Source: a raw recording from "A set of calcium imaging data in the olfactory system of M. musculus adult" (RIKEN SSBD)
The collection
In vivo two-photon GCaMP imaging of the adult mouse olfactory system, from sensory neurons to mitral/tufted cells, made to compare activity during nasal airflow (natural breathing, artificial sniffing or continuous flow) and during odors at several dilutions. Narrow strips were scanned at about 28 Hz to follow single sniff cycles.

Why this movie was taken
It is one trial of a series pairing benzaldehyde or valeraldehyde (1:100) with periodic or continuous airflow. Here, inferred from the file label: valeraldehyde 1:100, continuous airflow in place of sniff pulses; the odor itself may be pulsed. Target: mitral/tufted cells, dendrites in glomeruli (inferred). GCaMP variant not recorded. Both panels show the same 509 x 24 µm strip, 0.66 µm per movie pixel. Top: fluorescence, gray, fixed contrast. Bottom: dF/F against the mean of 47-52 s, blurred; black no change, red +30%, yellow +80%, white +150% or more, blue -25%, cyan -50%. 207 frames, 0.106 s apart, each the mean of 3 scans, covering 47.0-68.8 s of a 76 s recording. Stimulus times are not recorded; onset near 54 s is inferred from other trials. No motion or bleaching correction; no breathing trace. The trial was not selected and may be uneventful.

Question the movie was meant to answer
Does fluorescence along the strip change around the presumed odor period under continuous airflow, and if so where, when and in which direction?

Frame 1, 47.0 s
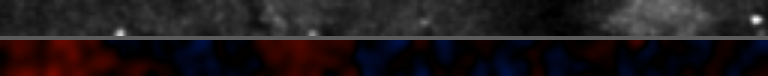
Mitral and tufted cells, the olfactory bulb's output neurons, are probably resting before odor here, with uneven ongoing activity. Each typically sends a primary dendrite into one glomerulus, where it meets axons of sensory neurons sharing one odorant receptor. Those axons release glutamate, calcium rises in the dendritic tuft and GCaMP brightens, while periglomerular and short-axon cells restrain both terminals and tufts. The strip probably crosses several glomeruli: the broad bright patch suggests a tuft dense in indicator or with higher resting calcium, the dim gap beside it a border or sparsely labelled neuropil, and the compact bright spots perhaps dendrites or small somata in cross-section.

Two separate territories, at the end away from the bright patch and partway toward it, sit only about 5-10% above their own baseline mean, while the bright patch itself is near zero. Such weak patchiness fits glomerulus-specific spontaneous or airflow-driven input, since sensory neurons also respond to air pressure in other work (PMC8007577), though noise could contribute. Sniffing normally packages input into pulses; continuous flow removes the imposed rhythm, so the trial asks whether valeraldehyde alone excites or suppresses particular glomeruli, and whether that response lasts or adapts.

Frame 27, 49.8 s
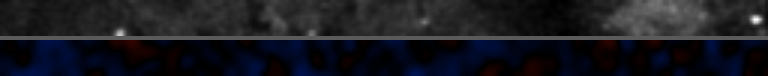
The mitral and tufted cells are still in their pre-odor state, and their ongoing activity now looks brief rather than tonic. The two territories that began 5-10% above baseline fall back within about 0.5 s, quick enough for a short calcium transient to clear if the GCaMP variant is fast. A transient of about 10%, the strongest of this interval, then passes through the tufts beside the dim gap at 48.1-48.3 s, with a weaker one in the stretch nearer the far end; neither builds into a sustained rise. By 49.8 s the strip is within about 3% of its own mean, too small a dip to call inhibition.

One guess is spontaneous bursting: in slice work, external tufted cells burst spontaneously (PMC8664379), which could light one territory without its neighbours. Most later patches are no larger than frame-to-frame noise, however. The compact bright spots hold their positions, arguing against sideways tissue movement, though not small focus shifts. The densely labelled tuft stays near baseline, a steady reference for any odor response.

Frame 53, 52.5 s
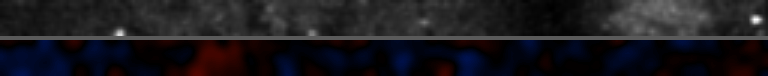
The mitral and tufted cells still show no sustained response, as expected before the presumed odor onset, but their activity sometimes spans more than one territory. Around 50.2 s a very weak rise, at most about 6%, touches several territories on the near side of the dim gap and is gone by 51.1 s. The far end is about 4% up at 51.6 s and back at baseline by 52.1 s. Smaller patches follow elsewhere, including one of about 6% at 52.5 s.

The tufts beside the gap tend to rise and fall weakly with the rest of the near side, which weakens my guess of bursting confined to single glomeruli. Shared sensory input or lateral coupling could do this, but so could a small focus shift. The dense tuft does not take part, arguing against uniform illumination drift. No sniff-like rhythm appears anywhere in the strip, whereas periodic airflow in companion trials drives clear 0.6 s cycles in several of these territories before odor. Continuous flow has therefore removed the imposed rhythm, and residual breathing adds none that is visible. With changes this small, many patches may be noise.

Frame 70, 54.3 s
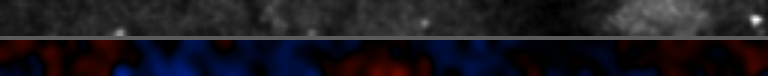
The mitral and tufted cells remain in their pre-odor state to 54.3 s; no territory has begun a clear odor response. A mid-strip territory on the near side of the dim gap is up only about 3-5% between 53.7 and 54.3 s, no more than its ordinary fluctuation, so it is not evidence of early valeraldehyde-driven glutamate release.

Its neighbour beside the gap is a few percent low at times, and the stretch nearer the far end dips about 4% only at 54.3 s. Periglomerular or short-axon cell inhibition between glomeruli could do this, but these dips are too shallow to tell from noise. Two compact spots at the strip's edge also fade briefly at 54.3 s, so slight tissue movement may contribute. The dense tuft stays near baseline. Everything seen so far is therefore background against which an odor response should stand out clearly.

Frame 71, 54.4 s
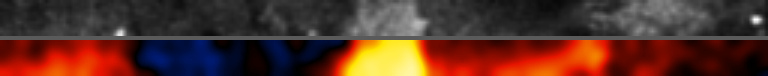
The mitral and tufted cells now respond strongly, almost certainly to valeraldehyde. Within one 0.1 s step, tufts in the mid-strip territory jump from near baseline to roughly 75-115% above their mean. This territory is about 48 µm wide with sharp edges, which fits a single glomerulus whose sensory axons have begun releasing glutamate together. Nothing comparable came before: all ongoing activity stayed within about 10%.

Excitation also spreads unevenly. The far end rises about 15-40%, the tufts just across the mid-strip border about 20%, and the neuropil through the dim gap 15-45%, strongest at the near flank of the dense tuft, while the dense tuft itself rises only about 12%. These could be glomeruli that are activated slightly later or through receptors with less affinity for this odor, though out-of-focus light may contribute. The stretch between the far end and the responding glomerulus stays within a few percent of baseline, either unresponsive or very mildly inhibited. The compact spots hold position, so movement is an unlikely cause.

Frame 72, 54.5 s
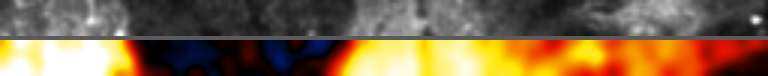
Valeraldehyde excitation now spreads across several glomeruli, each with its own timing. The mid-strip tufts led, but within about 0.1 s the far-end tufts overtake them, climbing from 15-40% to around or above 150% in places. The neighbour beside the dim gap, only about 20% up a moment ago, now reaches roughly 80-130%, and a thin dark seam between it and the mid-strip territory suggests two adjoining glomeruli. Differences in receptor affinity or local circuitry could set this order, though the first visible rise need not mark the first spike.

The dense tuft has joined too, at about 40-60%. Its smaller percentage may partly reflect its bright baseline rather than weak calcium entry.

The roughly 130 µm stretch between the two strongest territories stays near baseline, with abrupt edges. Scattered light therefore spreads little here, making the far-end response local. It has not dipped as its neighbours were recruited, so a lack of odor drive fits better than clear lateral inhibition so far.

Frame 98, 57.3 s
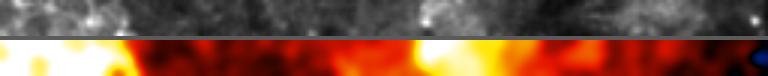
The mitral and tufted cells answer valeraldehyde as a train of rapid waves, one every 0.60 s. Mid-strip tufts peak at 54.5, 55.15, 55.8, 56.3 and 56.95 s, each time about 110-120% above baseline, and fall to 25-45% in between. The dense tuft follows closely, swinging between about 70% and 10%, the gap-side tufts between about 137% and 60-75%, and far-end tufts dip only briefly from saturation. In each cycle the mid-strip tufts lead the gap-side tufts by nearly 0.1 s, so the two sides of the seam behave as separate glomeruli.

So fast a return argues against simple adaptation. No such rhythm existed before odor, and 0.60 s is the artificial sniff period used in companion trials, so the odor is probably delivered in pulses within the continuous flow; residual breathing would have to switch on with the odor.

The poorly responding stretch splits in two. Its half nearer the far end climbs slowly to 20-25% by 56.6 s. The half beside the mid-strip glomerulus rises 10-18% in each trough and returns near baseline at each peak. That opposition could be lateral inhibition and release, or a delayed response of its own: its lag of about 0.35 s exceeds the roughly 0.15 s spread of input latencies reported between glomeruli (PMC8059884).

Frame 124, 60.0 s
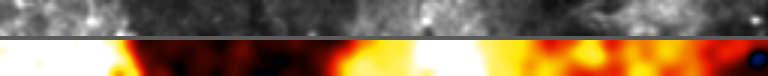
The mitral and tufted cells follow five more waves of valeraldehyde excitation, peaking near 57.6, 58.2, 58.8, 59.4 and 60.0 s, still 0.60 s apart. All responding territories take part in every wave. Mid-strip and dense tufts rise first and the gap-side and far-end tufts follow within about 0.1 s, so differences in input timing or local circuitry recur cycle after cycle.

The response adapts only slightly. Mid-strip peaks ease from about 120% in the first wave to 100%, dense-tuft peaks from about 70% to 60%, and gap-side peaks hardly change, so sensory transmitter is not strongly depleted. The far end dips further between waves, to about 90%. At the seam, by contrast, a compact structure sinks less in each trough, staying above 115%, as if its calcium accumulates from pulse to pulse.

The half of the poorly responding stretch beside the mid-strip glomerulus still rises 15-19% in every trough and returns near baseline at every peak. The regularity makes lateral inhibition or a delayed response likelier than chance focus shifts. Its other half drifts back from 20-25% toward about 5%, so that weak excitation does adapt. The compact bright spots shift by well under 1 µm, so movement explains little.

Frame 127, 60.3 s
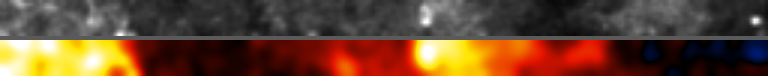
The mitral and tufted cells are losing excitation as the tenth wave ends. Every responding territory falls together, and those with the smallest rise reach baseline first. Dense-tuft dendrites go from about 60% above baseline to roughly zero within 0.3 s, and mid-strip tufts fall from about 100% to 20-30%. The gap-side tufts decline to about 70%, holding out longest beside the seam, and the far end still sits near 80-140%, although saturation above 150% could hide an earlier fall there.

Such a fast fall fits an abrupt pause in glutamate release, perhaps sharpened by periglomerular inhibition; slow adaptation fits poorly. The mid-strip level matches earlier troughs and the dense tuft is only slightly lower than in any of them, so this could be another gap between pulses or the odor's end. Another wave, if it comes, should start rising within about 0.2 s.

The near flank keeps about 25% while the adjoining dense tuft reaches baseline, so it probably belongs to another glomerulus. The poorly responding stretch rises slightly beside the fading mid-strip tufts, as it has in every earlier trough.

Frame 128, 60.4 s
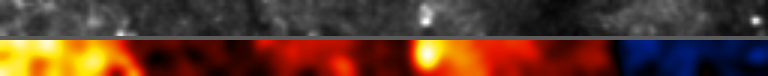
The mitral and tufted cells sink deeper than in any earlier trough, so the train of odor pulses is probably ending. The dense tuft is now below its pre-odor level, about 8% down across its width, and the mid-strip tufts are at about 10%, below their lowest earlier trough. Loss of odor drive could unmask inhibition from periglomerular or short-axon cells, or also silence ongoing input that was part of the baseline. The near flank still holds about 15%, with an abrupt border that supports a separate glomerulus.

The gap-side tufts dim to about 25-60%, except for a compact bright structure at the seam that stays above 100%, probably one strongly driven dendrite or small soma. Far-end tufts drop to roughly 50-105%.

The half of the poorly responding stretch next to the mid-strip glomerulus rises to about 20%. It has done the same in each trough, so a focus shift is an unlikely cause; release from lateral inhibition or a delayed response of its own fits better.

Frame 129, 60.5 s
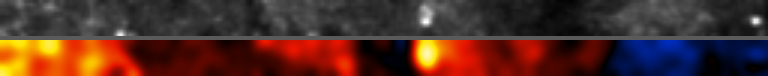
The mitral and tufted cells keep losing excitation in every responding glomerulus, and the next wave, due to rise by now, does not start. Far-end tufts ease from roughly 50-105% to about 35-75% above baseline, the gap-side tufts drop to about 10-35%, and the mid-strip tufts across the seam reach baseline. Calcium is probably clearing after glutamate release stopped; levels fall at similar fractional rates, so tufts that started highest simply take longest to return.

The dense tuft, by contrast, stays about 10% below baseline, so its suppression is levelling off. The compact seam structure shrinks slightly but its centre remains above 100%. A thick dendrite or soma has less membrane per volume to pump calcium out, so slow clearance could explain this as well as strong drive.

The half of the poorly responding stretch that rose earlier holds near 17% and does not rise further as its neighbours fade, which adds no support for release from lateral inhibition.

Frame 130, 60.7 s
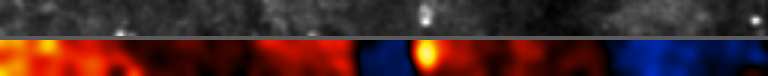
The mid-strip tufts now follow the dense tuft below their pre-odor level. From near baseline they sink about 5-10%, with sharp borders on both sides, so the fall includes one of the leading odor responders. The dense tuft stays about 11% down. Two glomeruli undershooting in turn suggests that ongoing input counted in the baseline has paused, that inhibition outlasts the excitation, or both. Both glomeruli follow airflow without odor in a companion trial with periodic flow, so they may well have airflow-driven input to lose.

The gap-side tufts keep declining, to about 5-20%, and the far end eases to roughly 25-55%, as expected if calcium is still clearing with little new glutamate release. The compact seam structure's centre stays above 100%, so its calcium clears more slowly or it is still being driven.

The adjacent half of the poorly responding stretch holds near 18%, longer than in earlier troughs, when the next wave cut its rise short. That opposition would fit reciprocal inhibition, or the tail of a delayed response. An eleventh wave should be at its peak now and is absent, so the odor has probably ended.

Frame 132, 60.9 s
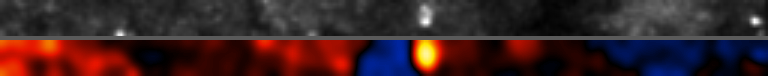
The mitral and tufted cells are still settling, but the undershoots no longer move together: the dense tuft, first to fall below its pre-odor level, eases from about 11% down to roughly 6% down by 60.8 s. The mid-strip tufts instead sink further, to about 10% down. Each glomerulus therefore probably has its own loss of ongoing input or its own local inhibition, with the dense tuft's starting and easing earlier. Its near flank settles within a few percent of baseline without undershooting.

Far-end tufts ease to about 10-35% above baseline and the gap-side tufts to about 5%, consistent with calcium clearing and no renewed sensory drive. The compact seam structure barely changes, its centre still above 100%. With its surroundings nearly at rest, continued firing or slow clearance within it is likelier than spillover from neighbours.

The adjacent half of the poorly responding stretch dims slightly, to about 15%, while the mid-strip tufts stay suppressed, which weakens the reciprocal-inhibition reading.

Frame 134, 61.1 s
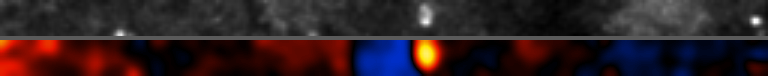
The mitral and tufted cells keep drifting toward rest, with no new wave of excitation. Far-end tufts ease to roughly 5-25% above baseline, and the gap-side tufts are now near zero apart from a weak patch toward the gap. This smooth tail fits leftover calcium clearing without fresh glutamate release. Earlier troughs never took the mid-strip tufts below about 20% up, whereas here they stay below their pre-odor level, and a wave due near 60.6 s has been skipped, so the odor has most likely ended.

The mid-strip tufts deepen to about 14% down across their width, with sharp borders, so a steady loss of ongoing input or lasting local inhibition fits. The dense tuft wavers around 5% down; its recovery is incomplete.

The adjacent half of the poorly responding stretch fades to about 10% while the mid-strip tufts sink further, again weakening reciprocal inhibition. The compact seam structure's centre remains near 100%.

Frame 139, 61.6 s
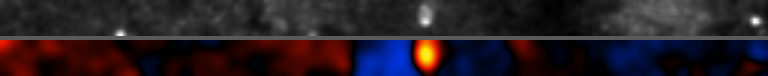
The mitral and tufted cells settle further, and no sensory wave returns although another would have been due near 61.2 s. Far-end tufts ease from about 15% to 8% above baseline, their decline now slow, as expected when the last odor-evoked calcium is cleared. The gap-side tufts pass from near zero to slightly below their pre-odor level, only a few percent, so any undershoot there is weaker and later than in the other glomeruli.

The mid-strip tufts stay about 15% down with no recovery. This suppression has now lasted about a second, so it looks like a maintained loss of ongoing input or lasting inhibition rather than a brief pause.

The compact seam structure's centre stays near 90-100% while far-end calcium has fallen severalfold since 60.5 s. A different calcium-clearance rate, as in a thick dendrite or soma, or continued firing would both fit. A repeat of this trial shows the same slow tail in the same place, so a chance focus shift is unlikely.

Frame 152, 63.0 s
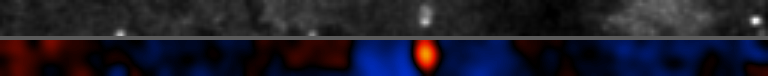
The mitral and tufted cells now look truly past the valeraldehyde response: with waves formerly every 0.6 s, about four have now failed to appear and no glomerulus re-engages by 63.0 s. The odor drive therefore probably ended around 60.2 s, after ten waves in nearly 6 s. Far-end tufts keep only about 5% above baseline, the last of their slow calcium tail.

The compact seam structure fades smoothly, its centre going from about 90% to 60%. That gradual decline makes slow calcium clearance more plausible, although firing that is winding down would look similar.

The mid-strip tufts reach their lowest level, about 16% down, near 62.5 s and are still about 13% down at 63.0 s behind sharp borders, so their suppression outlasts the odor by more than 2 s. The gap-side tufts slip to roughly 5-8% down from 62.8 s, the dense tuft sits about 7% low and the half of the poorly responding stretch nearer the far end about 4% low. Such shallow dips could be lingering inhibition or lost ongoing input. Uniform bleaching fits poorly, because the far end and the near flank of the dense tuft show no comparable deficit.

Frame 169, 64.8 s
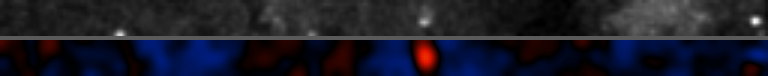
The mitral and tufted cells are nearly back at rest, with no new wave of excitation, which supports the valeraldehyde drive having ended near 60.2 s. Far-end tufts lose their remaining tail and by 64.8 s sit at baseline, so their odor-evoked calcium is essentially cleared.

The compact seam structure keeps fading smoothly, its centre from about 60% to 35%, its upper part dimming most. Its decline takes seconds, whereas the far-end tufts fell severalfold within one. Slow clearance from a thick dendrite or soma, or firing that winds down, would both fit; a saturated indicator could have prolonged its earlier plateau.

The mid-strip tufts recover gradually, from about 13% down at 63 s to 10% at 64 s and 6% at 64.8 s, with their borders softening. So smooth a return over nearly 2 s fits ongoing input coming back or inhibition relaxing, rather than a sudden burst. The dense tuft stays steadily about 7% low and the half of the poorly responding stretch nearer the far end about 5% low. These small deficits persist rather than deepen, so they show no clear new inhibition.

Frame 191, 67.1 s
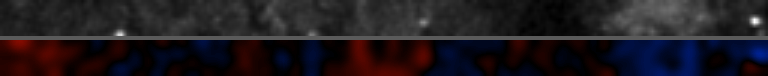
The mid-strip mitral and tufted cells complete their recovery from suppression. Their tufts return to baseline by about 65.4 s, then hover slightly above it, reaching only about 6-8% at 66.4 s and again at 67.0 s, with a weaker spell between. Because this rise stops abruptly at the seam while the gap-side tufts stay about 4% below baseline, it fits ongoing input or bursting within one glomerulus returning to, or just past, its pre-odor level.

The far-end tufts flicker up by up to about 5%, most clearly at 65.2 and 67.1 s, but these flickers do not track the mid-strip tufts over the interval, so a shared airflow or breathing input is not needed. All these changes are far weaker than the odor waves and close to the pre-odor fluctuations.

The compact seam structure's centre fades to about 10%, nearly merging with its surroundings. The dense tuft remains about 7% low. The half of the poorly responding stretch nearer the far end stays a few percent low apart from brief returns to baseline, and its other half and the dense tuft's near flank are within about 2% of it, so uniform bleaching cannot explain the dense tuft's deficit.

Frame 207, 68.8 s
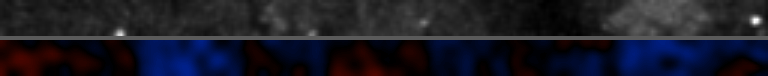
The mitral and tufted cells end the movie in weak, patchy ongoing activity, with no new valeraldehyde wave. Mid-strip tufts stay mostly 2-6% above their pre-odor level, dipping briefly below it at 68.2 s, and waver without a clear rhythm. Their average remains slightly up and bounded at the seam, so their glomerulus has kept its ongoing input, but single frames are within noise.

Far-end tufts flicker within about 3% of baseline and show no relation to the mid-strip tufts. Separate local bursting or noise fits better than a shared breathing or airflow input.

The half of the poorly responding stretch nearer the far end remains about 5% low, and 8% at 68.8 s, continuing a shallow deficit rather than starting a new one. Its other half stays nearer baseline, in keeping with two territories that also behaved differently during the odor. The dense tuft remains about 6% low. Lost ongoing input or lingering inhibition could cause this, with bleaching or focus drift contributing. The seam structure is back at rest, the last cell element to clear its odor-evoked calcium.

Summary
Olfactory sensory axons carrying one receptor converge on a glomerulus and release glutamate onto mitral and tufted dendrites, where GCaMP reports the calcium rise; local interneurons can restrain both partners. From 47 to 54.3 s these dendrites showed only weak, irregular activity, within about 10% of baseline. At 54.4 s mid-strip tufts jumped to about 75-115% above baseline within 0.1 s, and by 54.5 s far-end tufts had overtaken them and the gap-side and dense tufts had joined. Excitation then came in ten waves, 0.60 s apart, with little adaptation. The stretch between the far end and mid-strip responded weakly: one half rose slowly to 20-25% and faded, the other rose 10-19% between the waves. After the last wave, near 60.0 s, calcium fell with time constants of about 0.25-0.3 s. The dense tuft undershot by 60.4 s, and the mid-strip tufts from 60.7 s, recovering gradually by about 65.4 s. A compact structure at the seam stayed bright for seconds longer. Weak patchy fluctuations continued to 68.8 s.

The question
Yes: fluorescence changes strongly, at a time matching the presumed odor onset. Calcium rises from 54.4 s, reaching 150% or more at the far end, about 120% in the mid-strip, 135% in the gap-side and 70% in the dense tufts, in waves every 0.60 s until about 60 s. The intervening stretch responds weakly. Decreases follow: the dense tuft falls about 10% below baseline (60.5-60.7 s) and stays about 6-7% low, and the mid-strip tufts fall about 15% (61.1-62.8 s). A repeat of this trial gives the same sequence. The movie answers where, when and in which direction clearly. It answers the underlying question only partly: without stimulus times, a breathing trace or a blank-air trial, it cannot prove that valeraldehyde caused the response or what paced the waves under continuous flow.

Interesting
1. Excitation pulses every 0.60 s although no such rhythm precedes the odor. This is the artificial sniff period of the companion periodic trials, so the odor was probably pulsed within a continuous flow; residual breathing fits poorly. I am sure of the period, fairly confident of the cause. Valve and breathing records, and a constant-odor trial, would settle it.

2. The mid-strip glomerulus is excited, then sits below baseline for more than 4 s, ending sharply at the seam. It and the dense tuft, which also undershoots, both follow odor-free airflow in a companion periodic trial, so loss of airflow-driven input is plausible. In other work, suppressed calcium in these dendrites usually came with suppressed glutamate input (PMC8059884). Lasting interneuron inhibition remains possible. I am fairly sure the suppression is local, but unsure of the mechanism. Imaging glutamate or the sensory axons, and local GABA-receptor block, would test it.

3. The compact seam structure's centre is still near 90% at 61.6 s, then fades with a time constant of about 3 s while neighbouring tufts have settled; the repeat trial shows the same. It could be a thick dendrite or soma clearing calcium slowly, or a cell still firing. I am fairly sure it is cellular. A z-stack and targeted recording during imaging would decide.

4. Half of the poorly responding stretch rises between the waves and returns near baseline at their peaks. Lateral inhibition with release, or a delayed response of its own, could do this. I am confident of the timing, not the cause. Silencing the mid-strip input alone would separate them.

